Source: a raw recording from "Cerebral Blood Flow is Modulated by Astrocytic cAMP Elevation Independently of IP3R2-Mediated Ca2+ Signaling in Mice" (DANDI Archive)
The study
The authors ask whether raising cAMP in mouse cortical astrocytes changes blood vessel diameter, and whether this needs calcium release through IP3R2. Astrocytes of test mice express bPAC, an enzyme that makes cAMP under blue light.

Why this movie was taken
It is one of many recordings, a control for the bPAC mice: male, 12 weeks, ketamine-xylazine anaesthesia. The metadata list an Itpr2 mutant strain, but the caption says only control; IP3R2 status is unclear. Somatosensory cortex is seen from above with a one-photon macroscope; albumin-mScarlet labels plasma, so surface vessels are bright. Left: fluorescence. Right: smoothed change from the first 18 s, -5% (black) to +5% (white). Bright lines along both walls mean widening, dark lines narrowing; one of each means movement. Even brightening of all vessels can come from background bleaching. Blue light is on at 18.9-19.9 s; its leak can dim all vessels. The excerpt runs 0-119.2 s, 150 frames about 0.8 s apart, each averaging four raw frames. Small sideways shifts were corrected and broad brightness changes divided out, so global changes are hidden. No scale is recorded. It was not chosen for its content and may be uneventful.

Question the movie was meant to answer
Does vessel diameter or brightness change around a blue-light pulse in a control mouse, and if so where and when?

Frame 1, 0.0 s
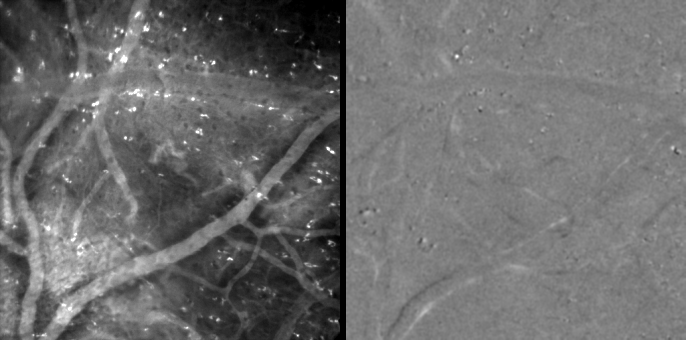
The pial vessels carry blood over the somatosensory cortex, and albumin-mScarlet fills their plasma, so the labelled column reports the lumen rather than the wall. Smooth muscle around arterioles sets their calibre through calcium-driven contraction, while venules mostly follow pressure and flow. A thick trunk crosses the field and receives or gives off finer branches, but without flow direction or a wall marker I cannot assign artery or vein with confidence. The faint, broad band crossing other vessels is probably an out-of-focus dural vessel. The bright puncta, many strung along it, may be meningeal or perivascular macrophages that have taken up albumin, though autofluorescence is possible.

Astrocyte endfeet wrap vessels within the cortex and, in other work, can influence their tone. In bPAC mice, blue light would raise astrocytic cAMP; this control tests what light, anaesthesia and spontaneous vasomotion do without that drive.

The pulse is still 18.9 s away, and the network is near its own baseline: the change map is mostly neutral. At one end of the trunk, one wall is bright and the opposite wall dark, which indicates a slight displacement of the vessel, probably from brain or tissue motion, rather than clear dilation or constriction.

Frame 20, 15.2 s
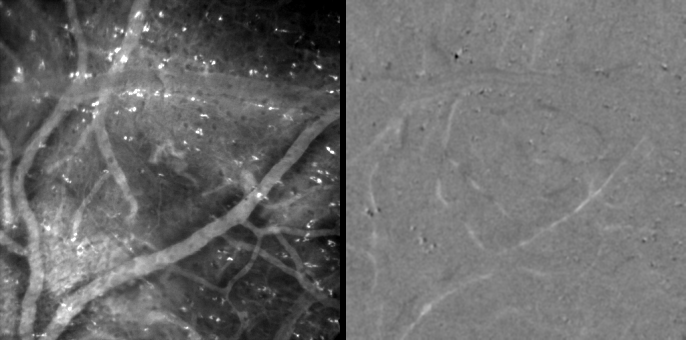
The vessels fluctuate before the light pulse, in two distinct ways. In the broad, probably dural vessel the change lies inside the lumen: a small tributary brightens from about 4.8 s, peaks near 7.2 s, then turns dark from 10.4 s and is darkest at 13.6 s. The adjoining edge of the larger vessel shows the same sequence before fading by 15.2 s. This suggests a venous confluence where laminar inflow stays as a separate stream: fewer red cells leave more labelled plasma, and more red cells displace or absorb its signal. If so, blood runs from the tributary into the larger vessel.

In the trunk the change lies at the walls while mid-lumen signal hardly moves. Its margin is dark around 9.6-11.2 s and bright at 14.4-15.2 s, together with the long curved pial vessel and a short side branch, and trunk and curved vessel are then both about 2% wider than at 10-12 s. I read this as a brief, shared widening, probably from a pressure or tone fluctuation, stronger at one wall and combined with slight displacement at one trunk end. It does not tell artery from vein. These spontaneous changes set the baseline for judging any light response.

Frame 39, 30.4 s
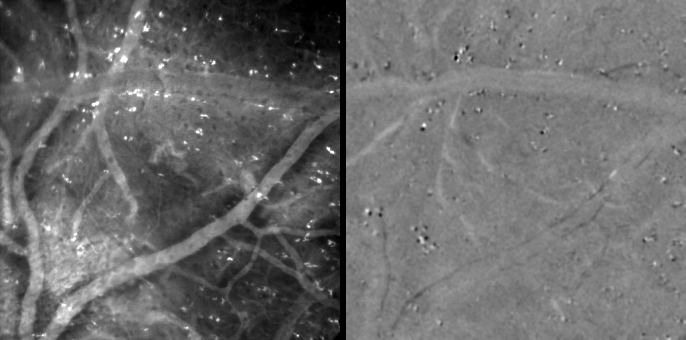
The broad, probably dural vessel begins a slow gain in plasma signal, while the pial network shows no clear light-locked dilation. Before the pulse its signal only fluctuates by about 0.3%; at 20-23 s it is back near baseline, and it then climbs to about 0.3% by 28-30 s. Two tributaries on opposite sides of it brighten at about 28.0-28.8 s. The trunk and the curved pial vessel gain a similar 0.3-0.5% of lumen signal in places from about 24.8 s, some 5 s after the light. Some nearby tissue rises too, so this could be a small gain in plasma or blood volume, or partly the brightness correction. The coiled structure, meanwhile, fades at the same slow rate before and after the pulse. Flowing blood gaining while stationary fluorescence loses is what background bleaching would produce, although fuller vessels remain possible.

At 19.2 s the vessels dim for one frame, the known leak of the pulse, and recover at once. The trunk loses its earlier bright line and carries thin dark ones from 22-25 s onward, near both margins in its middle stretch. Its middle is at most about 1% narrower than before the pulse, which is within its own fluctuation. Blue light alone can raise blood flow in ketamine-xylazine-anaesthetised mice, as another study warns (PMC10487464); any such effect here is weak.

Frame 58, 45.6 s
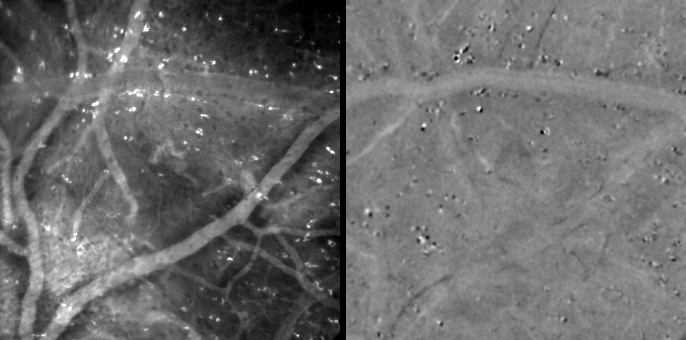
The broad, probably dural vessel keeps gaining plasma signal slowly, from about 0.3% near 29 s to 0.5% by 45 s. The gain is gradual, with no step at the pulse 26 s earlier, and the trunk drifts upward too as the coiled structure fades. Background bleaching or slow filling therefore fits better than a response to the light; slow focus drift is not excluded.

A tributary joining it on the same side as the curved pial vessel fluctuates faster: it brightens along its length at 32.8 s, fades as a bright patch lingers at the confluence at 33.6-35.2 s, then brightens again by 45.6 s. That order fits plasma-rich blood draining into the larger vessel, though it does not prove flow direction. Smaller branches flicker within seconds, probably from changing red-cell content.

At 38.4-40.0 s the network repeats the shared pulse seen before the light. One end of the trunk gains a dark line beside a bright one, which indicates displacement, the neighbouring curved vessel gains a bright line, and the vessels are on average about 1% wider. This mostly fades by 45.6 s, so the widening is brief and not sustained dilation.

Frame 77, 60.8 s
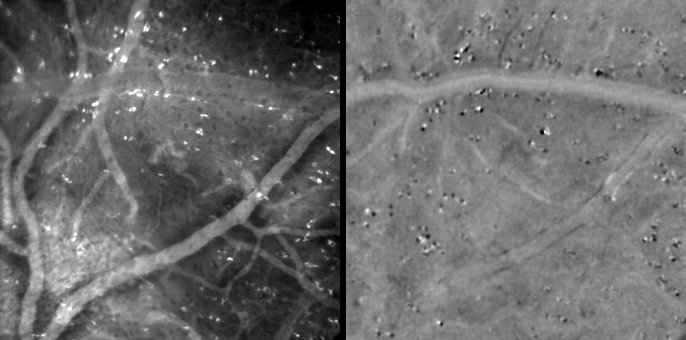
The pial network passes through another brief, shared pulse, which looks like slight widening and movement of the vessels rather than plasma streams. The trunk gains a narrow bright line along one margin by 50.4-52.8 s, largely loses it at 56.0 s, regains it at 58.4 s and loses it again by 60.8 s. The curved vessel and its short side branch brighten at much the same times, and at 52.8-54.4 s trunk and curved vessel are together about 1-2% wider. The signal sits at the walls while mid-lumen barely changes, as expected of a wall moving outward. It is uneven: one wall dominates along the middle of the trunk, short paired lines appear near its branch point, and one end has opposed bright and dark lines, so that end shifts sideways. A pressure or tone fluctuation reaching the whole network is the likely cause.

The broad, probably dural vessel does not follow these pulses. It climbs through the interval from about 0.5% to just over 1%, its fastest stretch so far, while its tributary brightens and then fades by 60.8 s. This tributary therefore probably does not supply the slow rise. Bleaching of the surroundings, gradual filling or slow focus change remain possible. A similar pulse preceded the light, so these pulses, 30-40 s after it, look spontaneous.

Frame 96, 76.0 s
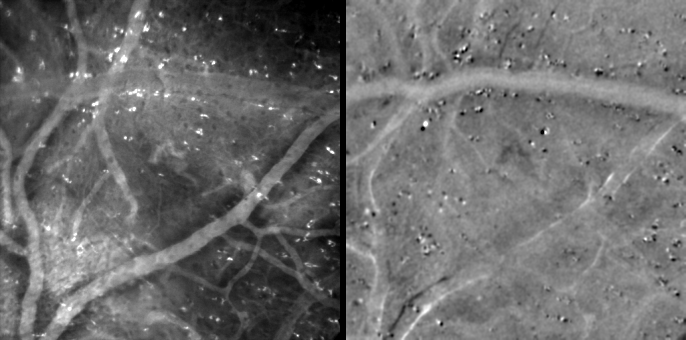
The pial network again enters its shared, short-lived state, probably a pressure or tone fluctuation that slightly widens and shifts the vessels. At 71.2 s the trunk, the long curved pial vessel across the field from it, and finer branches all gain signal, mainly along their walls. Most of this fades by 73.6 s and returns by 76.0 s. At 71.2-72.0 s trunk and curved vessel are about 1-2% wider than between pulses. Single breaths are an unlikely cause, because each frame averages about 0.8 s and anaesthetised mice usually breathe faster than that; an occasional deep breath could still contribute.

The trunk's middle margin switches from dark to bright, far more strongly at one wall than the other. Its far end keeps a dark line on one wall from 63.2 s with a brighter opposite wall: both walls there have shifted the same way by roughly 3% of the vessel's width since the pulse, so displacement or bending is the reading there. Short paired bright lines near the branch point at 76.0 s fit brief widening, which is not sustained.

The broad dural vessel continues its slow climb to about 1.3%, without joining these pulses. Nothing here, over 50 s after the light, looks light-locked.

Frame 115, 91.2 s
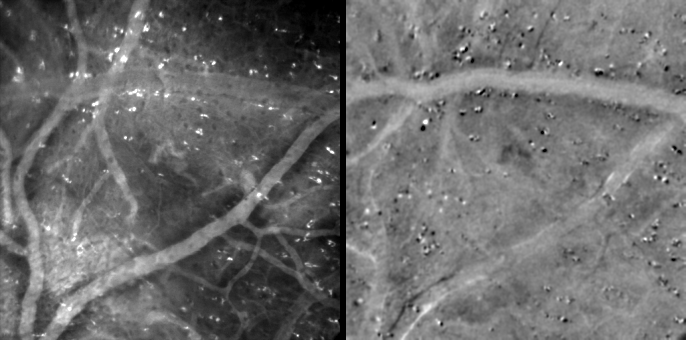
The flowing vessels are slowly gaining signal against their surroundings, most simply because stationary fluorescence bleaches while moving blood replaces its dye. The trunk's faint, even brightening, now obvious near the dural vessel and reaching farther along, has built gradually over more than a minute: its upper part is about 1.1% above baseline by 91.2 s and its middle about 0.6%. The coiled structure between the dural vessel and the trunk fades along an opposite slow course, to about -1.4%, as expected if it holds stationary fluorescence. The broad dural vessel stands at about 1.5%, not far above the upper trunk, so bleaching could account for part of its rise too. Gradual filling, more plasma or focus drift may add to it.

On top of this drift the vessels repeat their brief shared pulse, widening by about 1-2% at 90.4-91.2 s. The trunk's far end loses most of its opposed edge lines by 86.4 s and regains them by 91.2 s, so that displacement is reversible. A thin dark line along one mid-trunk margin at 86.4 s also fades. The curved pial vessel's margin dims by 80.8 s and returns with the pulse. No dilation or constriction is sustained, and nothing appears light-locked.

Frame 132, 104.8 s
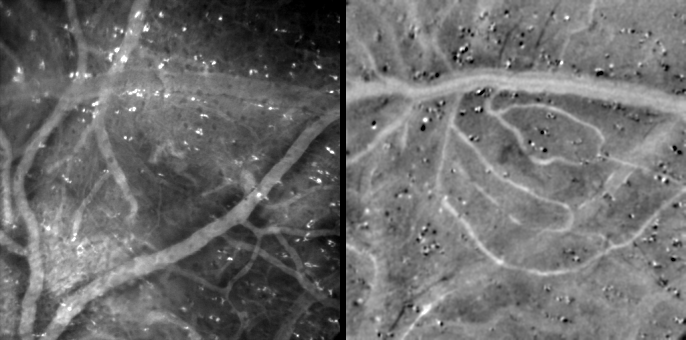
Fine vessels between the broad dural vessel and the trunk are briefly filling with plasma-rich, red-cell-poor blood. A first, weaker wave comes at 97.6-98.4 s, when separate stretches brighten and then partly join. These fade by 100.0-102.4 s, and by 104.8 s long, almost continuous loops appear, branching near the dural vessel. The outermost loop crosses the trunk without an evident junction, so these are probably dural vessels in a different layer.

Each loop brightens as a single line, so this reports lumen content or filling, not paired wall widening. Intermittent perfusion, with red cells entering unevenly, could explain it. A focus shift alone would not light isolated stretches while leaving the puncta largely unchanged. In this second wave the far limbs light up first, from 104.0-104.8 s, while the stems beside the dural vessel are still faint, which hints at drainage toward it.

The pial pulse behaves differently: the trunk's edge line and a widening of about 2% peak at 102.4 s, when the loops are faint, so the two events are not one common in-phase change. At 78-86 s after the light, this looks spontaneous.

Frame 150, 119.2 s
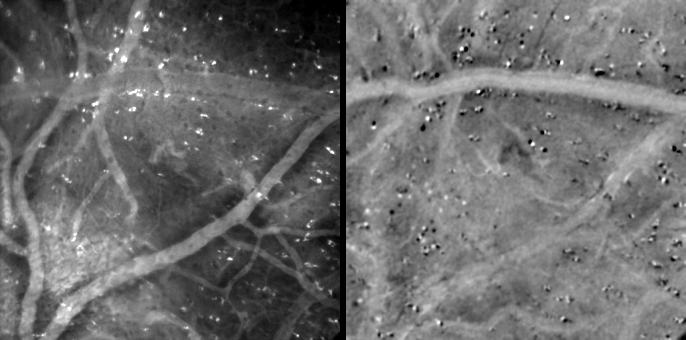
The fine vessels are clearing their plasma-rich blood toward the broad dural vessel, so they are probably small dural venules draining into it. Two separate loops show the same order. In the outer loop the distal stretch is bright at 104.8 s, its stem brightens at 105.6 s and peaks near 107.2 s; the distal stretch is back at baseline by 111.2 s while the stem is still bright, and the stem fades by 112.0 s. In the inner loop the far limb rises at 104.0 s and peaks at 105.6 s, each about one frame before its stem, and it also clears first. Signal thus arrives and leaves upstream first, presumably as red cells refill the vessels, though a lag of one 0.8 s frame is the limit of what can be resolved.

The dural vessel ends about 2% above baseline after a slow climb that is now flattening, so this transient cannot explain its rise. The upper trunk ends about 1.5% up and the coiled structure about 1.7% down, which keeps bleaching as a likely contributor. Thin dark lines flank part of the trunk at 112.0 s, where its middle is about 1% narrower for a moment, but they largely fade by 114.4 s.

Across the recording, blood content and slow signal drift change more clearly than diameter. Vessel widths end within about 1.5% of their starting values. With no light-locked, sustained dilation or constriction, spontaneous haemodynamics remains the best reading for this control.

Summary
Albumin-mScarlet marks plasma, so vessel signal reflects lumen size, depth, focus and red-cell content. Smooth muscle sets arteriolar calibre, while veins mostly follow pressure and flow. Three kinds of change run through the movie. First, the trunk, a long curved pial vessel and their branches share brief pulses, widening by about 1-2.5% with some sideways displacement. They come irregularly, near 14, 39, 53, 72, 77, 90 and 102 s, the first before the light at 18.9 s. Second, the broad, probably dural vessel stays within about 0.3% of baseline until about 24 s, then climbs slowly to about 2% by 119.2 s. The trunk rises more slowly (0.8-1.5%) while a coiled structure fades by 1.7%, as bleaching of stationary fluorescence would produce; filling or focus drift may add to it. Third, lumen content fluctuates: a dural tributary brightened and darkened before the pulse, and fine, probably dural venules filled with plasma-rich blood at 97.6-98.4 s and again at 104-111 s.

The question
The movie answers partly. I saw no sustained widening or narrowing locked to the light: pial vessel widths end within about 1.5% of baseline, and the middle of the trunk is at most about 1% narrower after the pulse, within its own fluctuation. The vessels dim for one frame at 19.2 s, which is the leak of the blue light. Trunk and curved-vessel lumens brighten by 0.3-0.5% in places from about 24.8 s, 5 s after the pulse; similar steps recur at some sites and some nearby tissue rises too, so I would not call it a response, but one recording cannot exclude it. The dural rise follows the pulse but is gradual, and slow drifts elsewhere were present before the light, so light is an unlikely trigger. Blue light alone is a real concern: another study cites it raising blood flow under ketamine-xylazine and saw dilation in awake control mice (PMC10487464). Global changes could be hidden by the brightness correction.

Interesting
1. The pial vessels widen briefly together, with signal at their walls rather than in mid-lumen, while the dural vessel does not join in. This could be spontaneous arteriolar tone changes, pressure fluctuation or deep breaths. I am fairly sure of the synchrony, not of the cause. Recording blood pressure and breathing, with a smooth-muscle marker, would separate them.

2. Fine, probably dural venules filled and cleared twice within about 15 s, and in the second wave signal reached and left the far limbs about one frame before the stems at the dural junction, in two separate loops. This could be intermittent red-cell entry. I am fairly sure of the transient and moderately sure of flow toward the dural vessel. Fast imaging with labelled red cells would test it.

3. The coiled structure between the dural vessel and trunk faded steadily, at nearly the same rate before and after the light, while flowing vessels gained. It may hold stagnant plasma or dye-laden cells that bleach without replacement. I am moderately sure; reduced flow or focus drift are alternatives. Brief local bleaching with recovery imaging, then macrophage and endothelial staining, would distinguish these, and trials without blue light would show whether the dural rise is the same effect.

